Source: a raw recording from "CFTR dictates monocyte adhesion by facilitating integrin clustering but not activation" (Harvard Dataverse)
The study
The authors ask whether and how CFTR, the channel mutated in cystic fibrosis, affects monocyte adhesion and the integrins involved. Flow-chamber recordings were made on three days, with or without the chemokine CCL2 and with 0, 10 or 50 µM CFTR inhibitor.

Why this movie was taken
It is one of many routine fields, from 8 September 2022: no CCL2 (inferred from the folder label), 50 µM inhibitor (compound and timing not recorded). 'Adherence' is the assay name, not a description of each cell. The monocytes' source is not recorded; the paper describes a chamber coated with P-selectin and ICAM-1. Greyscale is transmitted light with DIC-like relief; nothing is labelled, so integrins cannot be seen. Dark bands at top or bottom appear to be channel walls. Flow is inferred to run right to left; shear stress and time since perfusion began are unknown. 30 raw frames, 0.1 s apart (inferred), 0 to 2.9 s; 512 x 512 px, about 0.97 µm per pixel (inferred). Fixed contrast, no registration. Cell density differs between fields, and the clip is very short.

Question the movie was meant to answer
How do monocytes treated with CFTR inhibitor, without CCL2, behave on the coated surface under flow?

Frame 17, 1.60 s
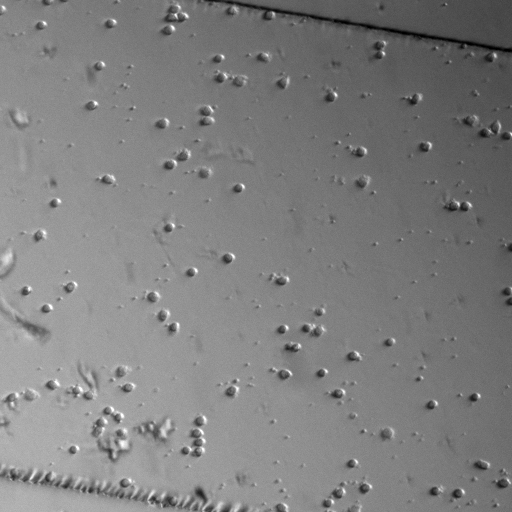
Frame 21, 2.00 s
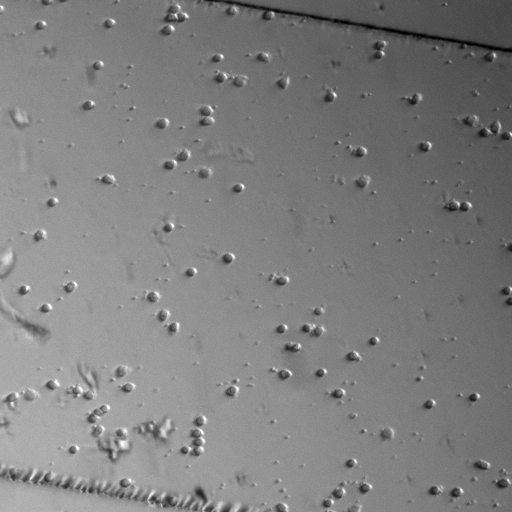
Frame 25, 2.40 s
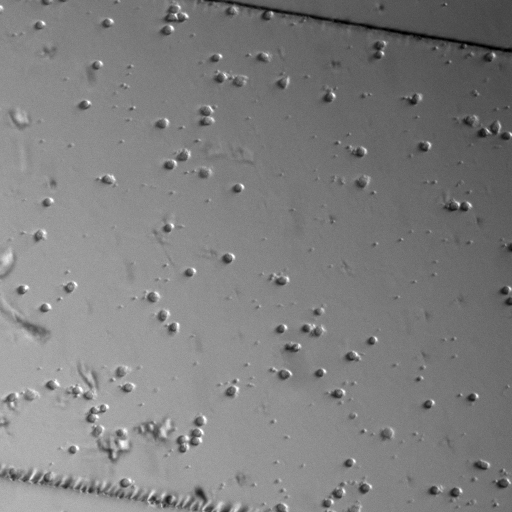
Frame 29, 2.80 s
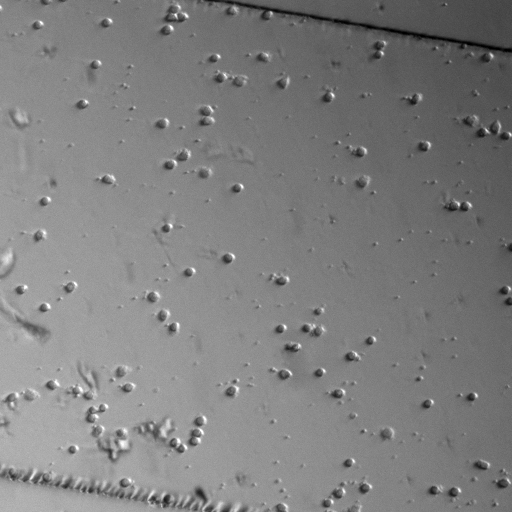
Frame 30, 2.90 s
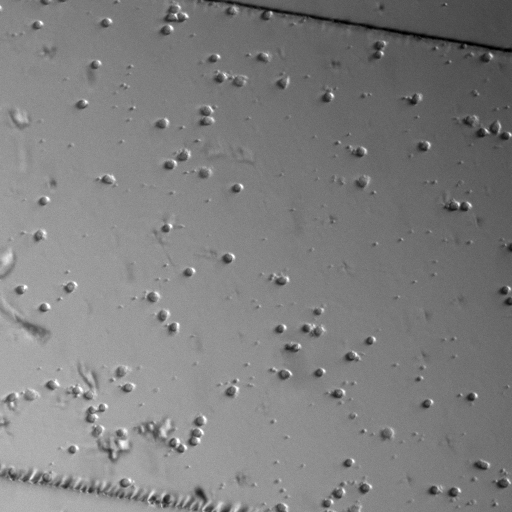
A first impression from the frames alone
A thin strand joins two monocytes after one slips past the other, and lengthens without breaking. Seen: at about 1.8–1.9 s one cell slides roughly 20 µm past its neighbour. From 2.0 s a thin band joins the two, and by about 2.4–2.9 s it is a distinct strand spanning a widening gap. The upstream partner is pulled a few micrometres as the slip ends. Known: leukocytes pull membrane tethers from substrates and from each other, and monocytes carry both PSGL-1 and L-selectin. Inference: the strand bears load, so an attached cell brakes its neighbour and slip is shared within the group. The small body that bridged the pair beforehand may be the seed of the strand.

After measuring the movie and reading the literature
A monocyte swings around its neighbour, staying joined
In one case, a monocyte that lost its hold swung around its neighbour in the flow and stopped downstream, visibly joined to it (or to a cell it landed against) by a strand that faded as the pair crept apart; what the strand is made of and whether it held the cell back were not tested.

The strand's composition, its load and its origin could not be tested in unlabelled images at 10 frames/s, and the one origin test I could run came out against my first reading. What follows is one strand in one of three swings examined.

Under flow, a monocyte losing its grip should be carried away or slide to its next bond. Cell Q instead sat beside cell P for 1.7 s at a constant 12.0-12.3 px, then in frames 19-21 blurred, swung about 130 degrees round P and stopped downstream against a third cell. From frame 22 a dark band joins P to the stopped cell. It straightens and fades from about 48 to 32 grey levels while the centres part from 9.9 to 11.75 px. It does lengthen, but by about 1.8 µm and never beyond the original spacing.

The band is not a fixed mark. In field 3, same treatment, another cell swings to nearly the same angle and spacing and the gap stays free of any band (0-2 grey levels in 8 frames). In a second event in this movie a band is brief and gone within two frames. Of 14 other horizontal pairs, 13 score 20 or less and one 34; some touching clusters in other frames score as high. Raw single frames were used, without averaging or registration. Exposure blur affects frames 19-20 only. Two-dimensional projection cannot show whether the strand ends on Q or on the third cell, and the 3 s clip hides its earlier history and its fate.

I first took a dark neck before the slip as proof of an old link. Field 3 has an equally dark neck and no strand afterwards, so contact alone explains it. An old link and a strand drawn from the contact are equally open.

Does it bear load? P steps about 3 px downstream during the swing. P and Q then creep in step: over eight steps their correlation, 0.91, exceeds that of all 16 other cells with P; the shorter window is weaker evidence, since two unrelated cells reach 0.89 and 0.94. The pivot moved in both swings with a band and not in field 3. Against this, both moved pivots were already creeping, the second event's pivot kept moving after its band vanished, field 3's cell stopped without any strand, and collision or a small early flow pulse is not excluded.

Secondary tethering of monocytes to adherent leukocytes is known (PMC6527602), as are load-bearing leukocyte tethers on P-selectin (PMC4928115). What is left as new is one visible strand after a swing round a neighbour. The source paper could not be opened. Nothing about CFTR follows.

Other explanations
1. Strand drawn from the contact during or just after the slip (first reader). For: no clear strand until frame 22; it fades and straightens; the earlier neck is no darker than ordinary contacts. Against: spacing never exceeds the earlier spacing, so no drawing-out is needed. 0.5, level with a pre-existing link.

2. Platelet, debris or DNA bridge rather than monocyte membrane. For: small bodies beside Q; another cell carries an appended body that tumbles with it; debris nearby; contrast is high for the sub-micron tubes of PMC4928115. Against: nothing specific, no label. 0.4.

3. Edge effect or fixed line. For: a few touching clusters score as dark. Against: C at nearly the same spacing and angle scores 0-2, and the strand moves with the cells. 0.05.

4. Strand passive; Q stopped by R or by new bonds. For: Q and R come to rest together; in C a swinging cell stops with no strand (1 of 1). Against: P's step and the P-Q step correlation. 0.35 as the whole stop; very likely as part.

5. P's step was a collision or its own bond failure. For: one step, 10 frames/s, P already creeping, and B's pivot keeps moving without a band. 0.3.

6. Strand runs from P to R, not to Q. For: its end lies at the Q-R junction. 0.15.

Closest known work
Nearest: PMC6527602 (opened in part), a review stating that L-selectin/PSGL-1 binding in trans mediates secondary tethering of monocytes to already adherent leukocytes. Same: leukocyte-leukocyte link under flow involving monocytes. Left as new: one visible strand after a swing around the neighbour.

PMC5437312 (opened in part): mouse neutrophils tether to and roll on neutrophils rolling on P- or E-selectin, then transfer to the surface; blocked by anti-L-selectin. Differs: no strand in the passages read.

PMC4928115 (opened in part): neutrophil tethers 2-30 µm long on P-selectin bear load; breakage gives microjumps. Differs: anchored to the substrate.

PMC8230032 (opened in part): review of tether mechanics; cites tethers of neutrophils attaching to platelets or P-selectin seen by DIC (Schmidtke and Diamond 2000, not opened).

PMC3656870 (opened in part): long membrane tethers of THP-1 cells on VCAM-1 by AFM; no neighbouring cell.

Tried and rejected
My own first reading, that the pre-slip neck proves an old link, was withdrawn: the same measure is equally high in field 3, which ends with no strand. Fixed line: rejected, it moves with the cells. Drift or repeated frames: rejected. Edge effect: rejected for isolated pairs, not for touching clusters. Swapped identities: unlikely, P matches its template at 0.92 in frame 20. Field-wide flow pulse: median creep is 0.29 px at frames 20-21 against 0.16-0.19 nearby, after the slip had begun, and flat (0.16-0.17) at frames 28-30, so a small pulse early on is not excluded. Inhibitor effect: not testable. Handling errors: the first enlargement was on the wrong aggregate; threshold centroids merged Q with R and the strand, replaced by template tracking; the Q template is poor at frame 21 (0.71); separate templates before and after the slip leave about 1 px uncertainty (my estimate) in comparing spacings; a mistyped id opened an unrelated paper.

